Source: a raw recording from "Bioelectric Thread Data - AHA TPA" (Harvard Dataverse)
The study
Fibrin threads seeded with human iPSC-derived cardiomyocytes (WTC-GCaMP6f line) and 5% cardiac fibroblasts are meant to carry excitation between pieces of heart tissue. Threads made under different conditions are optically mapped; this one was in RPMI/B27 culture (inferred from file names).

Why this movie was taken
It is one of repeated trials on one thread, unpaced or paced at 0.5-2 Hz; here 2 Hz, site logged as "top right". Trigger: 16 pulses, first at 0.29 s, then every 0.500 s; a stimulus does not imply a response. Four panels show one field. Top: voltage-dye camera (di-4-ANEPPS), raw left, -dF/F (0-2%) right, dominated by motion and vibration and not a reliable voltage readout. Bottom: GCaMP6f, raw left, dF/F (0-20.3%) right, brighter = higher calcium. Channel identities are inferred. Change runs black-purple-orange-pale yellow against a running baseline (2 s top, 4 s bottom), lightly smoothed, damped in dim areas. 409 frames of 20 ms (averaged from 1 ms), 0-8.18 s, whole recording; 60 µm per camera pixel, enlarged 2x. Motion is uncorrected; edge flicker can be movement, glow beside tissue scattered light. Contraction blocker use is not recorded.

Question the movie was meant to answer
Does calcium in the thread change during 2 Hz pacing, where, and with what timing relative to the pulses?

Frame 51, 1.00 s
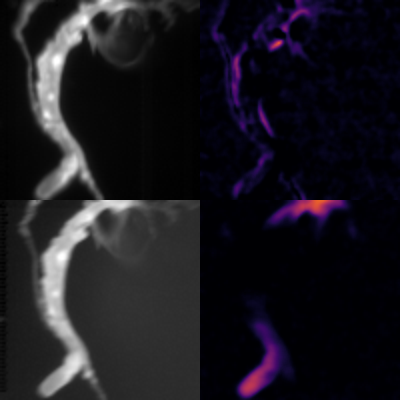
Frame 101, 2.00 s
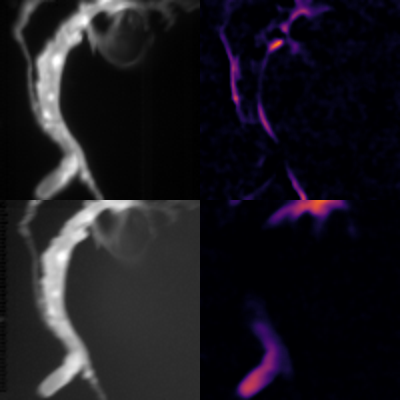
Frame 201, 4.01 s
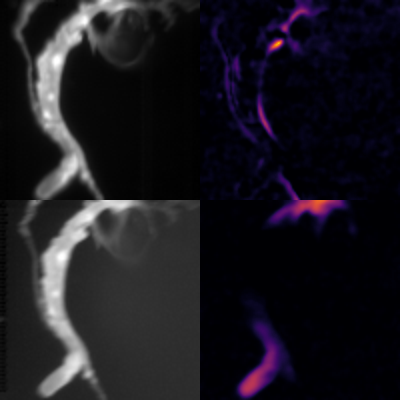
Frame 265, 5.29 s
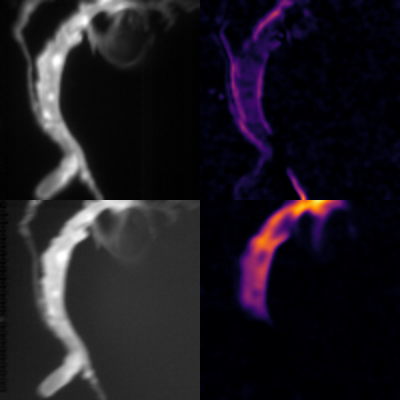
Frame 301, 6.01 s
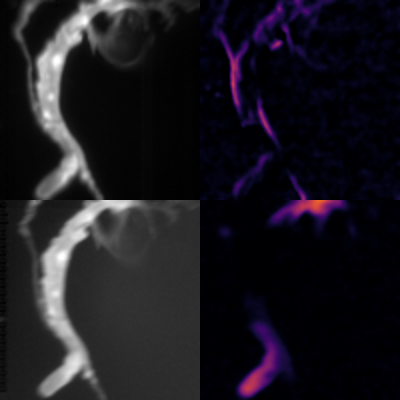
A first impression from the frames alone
The side strand shows its own calcium event on only two beats, about 5 s apart. Seen: a small GCaMP6f rise appears beside the thread at 1.00, 1.16 and 1.38 s, and again at 6.01, 6.07 and 6.30 s, with a trace at 6.54 s. It coincides with a raw-visible knot on the side strand. It is absent at 0.92, 1.62 and 5.83 s, and absent at similar phases of other beats (0.00, 0.24, 2.00-2.33, 3.03, 4.01, 5.13, 7.00-7.24, 8.18 s). The main thread beats almost identically every cycle, so movement driven by it should recur on every beat, which makes a pure contraction artefact less likely. Inference: a few cardiomyocytes in the strand may fire slowly by themselves, or be so weakly coupled that they follow only about one in five thread beats (both events start at nearly the same beat phase). A fibroblast calcium event is also possible. The notes treat the tissue as one conducting path and do not mention this.

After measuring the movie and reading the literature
A side strand keeps its own slow beat
In all four paced recordings of one human heart-cell thread, a small spot on a thin strand beside it brightened twice, about five seconds apart, without keeping a fixed time to the thread's beat, and in six of eight events the activity then crept slowly up the strand.

Untested first: nothing was cut, stained or singly stimulated, voltage is unreadable, and each 8 s recording gives one interval. Cause and mechanism below are therefore inferred.

A fibrin thread seeded with human heart cells beats about once a second, once per two stimuli. Beside it runs a thin strand with a small knot. The first reader saw the knot brighten on only two beats. That is correct: in raw calcium images it rises at 0.94 and 5.86 s by 6-7%, about twenty times the residual noise, while adjacent background does not. Rise (0.2 s) and width (0.54 s) match the thread's own transient, favouring heart muscle over fibroblasts.

The event also travels. Activity reaches mid strand about 0.3 s later and a clump at the field's top edge about 0.7 s later, near 1.3 mm/s against about 11 mm/s in the thread. Averaging 20 ms frames cannot create such delays.

All four paced recordings show two knot events, 8 in total, at intervals 4.92, 4.72, 4.89 and 5.32 s. In 024, with the same thread timing as here, phases are 0.38 and 0.10 instead of 0.80 and 0.72. No preferred phase appears in 8 events, though power is low. The strand between thread and knot does not lead the knot in the 8-event average. Following the thread at a fixed delay is thus excluded; following at a widely varying delay is not. The knot led an orderly spread in 6 of 8 events, failed to spread in 1 (011), and in 1 (014) fired almost together with the clump, the strand between them last, as if two fronts met. A right-edge site keeps another schedule.

The best reading is a slow pacemaker that the thread does not capture, a tissue-culture counterpart of parasystole (0.8 for not being driven beat-by-beat, 0.6 for automaticity in the knot itself). Against it: the one readable unpaced recording, 002, has no knot event in 8 s although a matched filter would have found one; 000 drifts too much to judge. First events fall within 0.32-1.11 s of recording start in 4 of 4 paced movies (post hoc p about 0.017), hinting at a reset. Beat-locked leakage at the knot slightly exceeds background. Tissue below or outside the field could be the driver.

The dataset record does not mention this and no paper was found. The nearest opened paper, PMC12900431, already treats human iPSC-cardiomyocyte oscillators and parasystole. What is left is one imaged example on one thread. Minute-long recordings with and without pacing, and a cut between knot and thread, would decide.

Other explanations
1. Weak coupling, following about 1 in 5 thread beats. Against: 024 and 025 differ in phase at the same thread timing; about 5 thread beats per interval in 025 but about 8 in 011; no leading signal in the strand below (8-event average). For: a variable delay could hide coupling; knot beat-locked leak slightly exceeds background. 0.12.
2. Motion, scatter, or processing artefact. Against: see observation; ordered spread and 8 of 8 repeats. 0.01.
3. Fibroblast calcium event. Against: 0.2 s rise and thread-like 0.54 s width; the GCaMP line is the iPSC line. Whether fibroblasts carry GCaMP is not stated. 0.05.
4. Drive from tissue out of view or under the strand. For: the top clump fired with the knot, not after it, in 1 of 8 events; a separate right-edge site fires at 2.32, 7.75 (024), 3.59, 7.80 (014), 2.45, 6.91 (011) and once, at 6.72 s, in 025, 4.9-7.0% against 1.7-2.7% maxima in neighbouring patches. Against: knot first in view in 7 of 8 events including the non-spreading one. 0.25.
5. Illumination or recording start. For: clustered first onsets. Against: none in 002; second events at 5.2-6.0 s. 0.2 as a reset, 0.03 as sole cause.
6. Calcium wave rather than electrical relay for the 1.0-1.7 mm/s spread. Untestable here; 0.3 for the spread.
(Rivals overlap and do not sum to 1.)

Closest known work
Nearest opened: PMC12900431 (passages). hiPSC-CM spheroids beating at 0.33-1.26 Hz, phase response curves, entrainment, and a modulated-parasystole model with delay into and out of a focus. Same: an independent human iPSC-CM oscillator beside another rhythm. Differs: spheroids coupled to light-driven HEK cells, plus patient ECGs. Left as new: imaging of an apparently uncaptured focus, slower (about 0.2 Hz), on a side strand of one paced fibrin thread, with slow, once-failing exit.
PMC7210299 (opened, passages): hiPSC-CM clusters with conduction delay between them; no independent slow rhythm in the passages read.
PMC4585316 (opened, passages): murine stem-cell-derived cardiomyocyte strands, 5.5 cm/s, no conduction block; here about 0.10-0.17 cm/s with one failure.
PMC517946 (abstract only): rat myocytes beating independently, then joining through microchannels.
PMC11263024 (abstract only): grafted stem-cell cardiomyocytes as ectopic pacemakers.
PMC12666964 (abstract only): clinical parasystole and entrance block.

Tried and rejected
- Fixed phase to thread or stimulus: not found in 8 events.
- Motion or scatter: rejected with centroid and matched background.
- Precursor from the thread side: not found in the 8-event average; the same measurement shows the later mid-strand rise (half-rise 0.38-0.40 s), so it can resolve order.
- Missed detection in 002: a matched filter gives at most 0.06 of a 025 event at five positions, against 0.81-0.90 for the 8 paced events, so the absence is real for 8.18 s. 000 unusable: slow drift.
- First strand tracing jumped onto the thread, and automatic knot search failed in 000 and 002; both redone.
- Other dim loops at upper right: no clear local events.
- Averaging: 20 ms bins of 1 ms frames cannot create or delay events by 0.2-0.9 s. All timings use raw panels, not the running-baseline dF/F. Each recording is whole, not an excerpt, but 8.18 s allows only one interval each. Projection could place deeper tissue under the knot. Compression may affect sub-percent signals such as the beat-locked leak.

